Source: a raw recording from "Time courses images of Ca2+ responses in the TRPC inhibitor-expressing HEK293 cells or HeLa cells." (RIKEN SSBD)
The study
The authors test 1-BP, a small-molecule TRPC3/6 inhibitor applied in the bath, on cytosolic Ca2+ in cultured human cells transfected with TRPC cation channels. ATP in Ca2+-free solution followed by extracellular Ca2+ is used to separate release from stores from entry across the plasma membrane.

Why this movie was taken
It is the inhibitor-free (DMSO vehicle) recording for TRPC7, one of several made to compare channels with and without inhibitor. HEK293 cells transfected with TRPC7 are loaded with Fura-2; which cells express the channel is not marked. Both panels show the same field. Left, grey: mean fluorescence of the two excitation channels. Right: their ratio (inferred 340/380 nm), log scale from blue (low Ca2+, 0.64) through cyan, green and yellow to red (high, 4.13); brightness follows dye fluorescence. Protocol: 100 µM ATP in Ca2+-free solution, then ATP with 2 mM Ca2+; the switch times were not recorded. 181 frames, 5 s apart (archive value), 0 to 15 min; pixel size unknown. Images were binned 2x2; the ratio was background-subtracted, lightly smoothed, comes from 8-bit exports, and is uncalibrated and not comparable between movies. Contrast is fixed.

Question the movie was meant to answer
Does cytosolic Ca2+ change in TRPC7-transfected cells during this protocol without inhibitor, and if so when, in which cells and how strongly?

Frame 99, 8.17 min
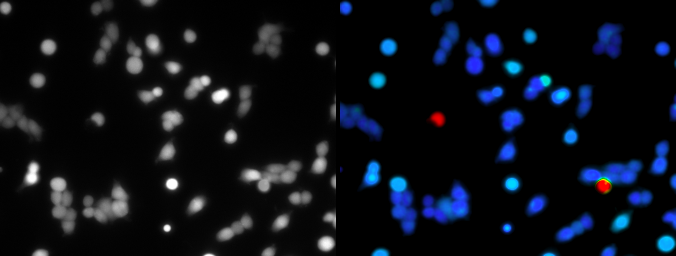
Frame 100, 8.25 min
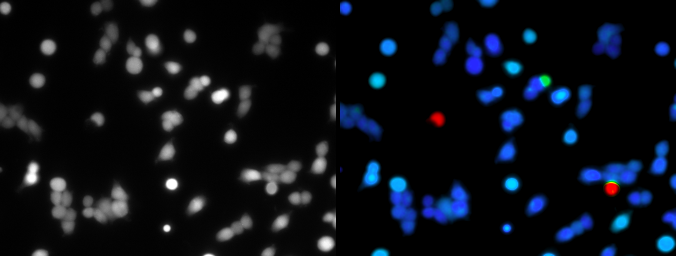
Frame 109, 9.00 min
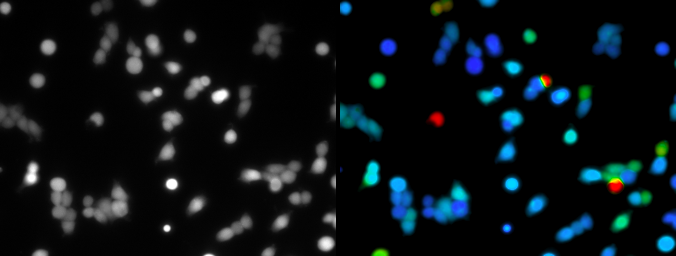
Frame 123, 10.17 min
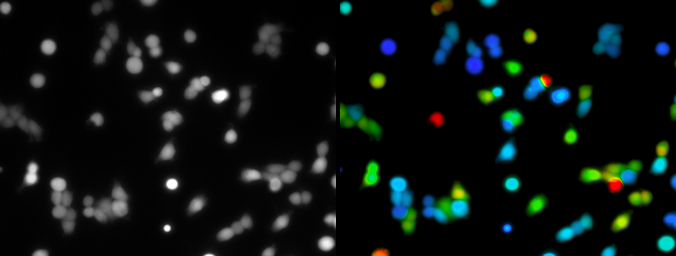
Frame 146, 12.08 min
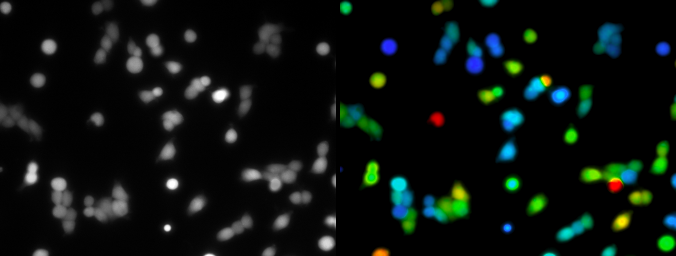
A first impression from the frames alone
Weak ATP release but near-maximal, partly reversible Ca2+ entry: best candidate for a strong TRPC7 expresser. Seen: it responds late and weakly to ATP, then climbs steadily from 8.17 min to the scale limit by about 9.0 min while touching partners stay low, and later falls clearly below the limit by 14 min while keeping its dye. Inference: partial recovery argues against simple rupture and suggests high regulated channel activity, possibly TRPC7 expression that also left the stores low. A transient leak in a stressed small cell remains possible.

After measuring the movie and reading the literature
One small cell takes up calcium unusually strongly
One small round cell of 68 traced released little calcium when stimulated but took up very much once calcium returned, then largely recovered; the movie cannot show whether the added TRPC7 channel, the cell's own channels or a passing injury caused this.

The tests that would name the cause, a TRPC7 tag, untransfected controls, store content and blockers, cannot be run on this movie. What can be said concerns one cell among 68 traced.

That cell behaves as the first reader described. After ATP in Ca2+-free solution it rose about 25 s late and only 1.5-fold, against a field median of 2.55. When Ca2+ returned it began rising at frame 98-99, was near 4 by frame 109 and peaked near frame 118, then fell to about 1.5. Its entry is the largest of 68 in fold and linear terms, with one damaged-looking cell pinned at the scale limit. Shifting the measured spot lowers the fold to 4.8-5.2, level with the next cell.

It is not a display effect. The far edge follows the same curve as the centre, the cell barely moved, and grey and ratio changed in opposite directions. Smoothing and 8-bit export can alter peak height but not create minutes of rise and fall.

Recovery argues against simple rupture. Cell 8 is the contrast: it drifted upward before Ca2+ returned, jumped to the limit and stayed there. Two measurements temper this. At a 15% threshold only the candidate and cell 8 rise by frame 99, as the solution switch sweeps a loose cell through. And a dye index calibrated on 36 other cells leaves room for a small dye loss. A leak that resealed remains possible.

Calling it a strong TRPC7 expresser goes beyond the evidence. ATP release does not predict entry in TRPC7 or TRPC3. Low release with high entry occurs in 3 of 68 positions against 1.75 expected, and one of the three is contaminated by the landing cell; in TRPC3 it occurs in 1 of 91 against 2.8 expected. Cells 36 and 67 have both strong release and strong entry, so they are at least equally good candidates. Native store-operated entry in a cell with poorly filled stores is an open rival; HEK-293 cells can show prominent entry of this kind.

The source paper, PMC9266111, describes average TRPC7 curves and reports TRPC7 insensitive to 1-BP, so the suggested 1-BP test could not identify it. I read passages, not the figures. Verdict: a real outlier with largely reversible entry; its cause is untested, TRPC7 is plausible, and a TRPC7 effect on stores is speculative.

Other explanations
These overlap, so the percentages need not add to 100.
1. Native store-operated entry in a cell with poorly filled stores, about 25%. For: weak late release, slightly raised resting ratio, immediate entry; HEK-293 cells can have prominent store-operated entry that varies between clones (PMC10083721). Against: 7 other weak ATP responders (0, 1, 3, 15, 17, 38, 46) entered only 1.0-1.5-fold, though they may be unresponsive for other reasons. Store content untested.
2. Transient leak or stress with resealing, about 25% (raised after). For: small, round, bright; onset shared with cell 8 and with the solution switch, when a loose cell was swept through; possible small dye loss. Against: cell 8 drifted up beforehand and stayed pinned, whereas this cell was flat and recovered.
3. Small-cell geometry as sole cause, about 10%. Against: small cells 2 and 7 (about 4.8 px, candidate 4.9) entered only 2.1-2.2-fold.
4. Display, motion or spillover artefact, under 3%. Smoothing, binning and 8-bit export could blur edges or alter the peak height, but not produce a rise and fall lasting minutes at the far edge. Nothing was averaged over time or projected.

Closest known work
Nearest: PMC9266111 (opened in passages): same protocol and channel, average curves; what is left is this one cell's pairing of weak release with large entry. PMC10083721 (opened in passages): HEK-293 store release and prominent store-operated entry, with clone-to-clone variation cited; no TRPC7. PMC4580325 (opened in passages): store content and receptor level may cause heterogeneous release, including ATP responses in HEK293; no TRPC7 and no release/entry pairing in the passages read. PMC7072192 (opened in passages): HEK cells lacking IP3 receptors have reduced store-operated entry despite normal store content; there impaired release goes with reduced entry, opposite to this cell. PMC8910688 (abstract only): TRPC7 biosensors in HEK293 after receptor activation.

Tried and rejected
Low-ATP quarter with top-tenth entry: 3 of 68 (6, 8, 52) against 1.75 expected by shuffling, p=0.24; 1 of 91 in TRPC3 against 2.8. Cell 52 must be discounted: a red loose cell landed against it at frame 99 and its grey rose from 111 to 136. That leaves the candidate and damaged-looking cell 8. With 6, 8, 46, 52 and 56 removed and thresholds recomputed, 1 of 63 meets the rule. Spillover: rejected by far-edge trace. Motion: about 1 px. Frame-98 brightness jump: too brief. Rupture: disfavoured by recovery, not excluded as a transient leak. Dye conservation from a weight fitted on this cell: replaced by an independent weight, which is less favourable. TRPC6: not testable. Searches for TRPC7 lowering stores or release/entry variation: no direct match.

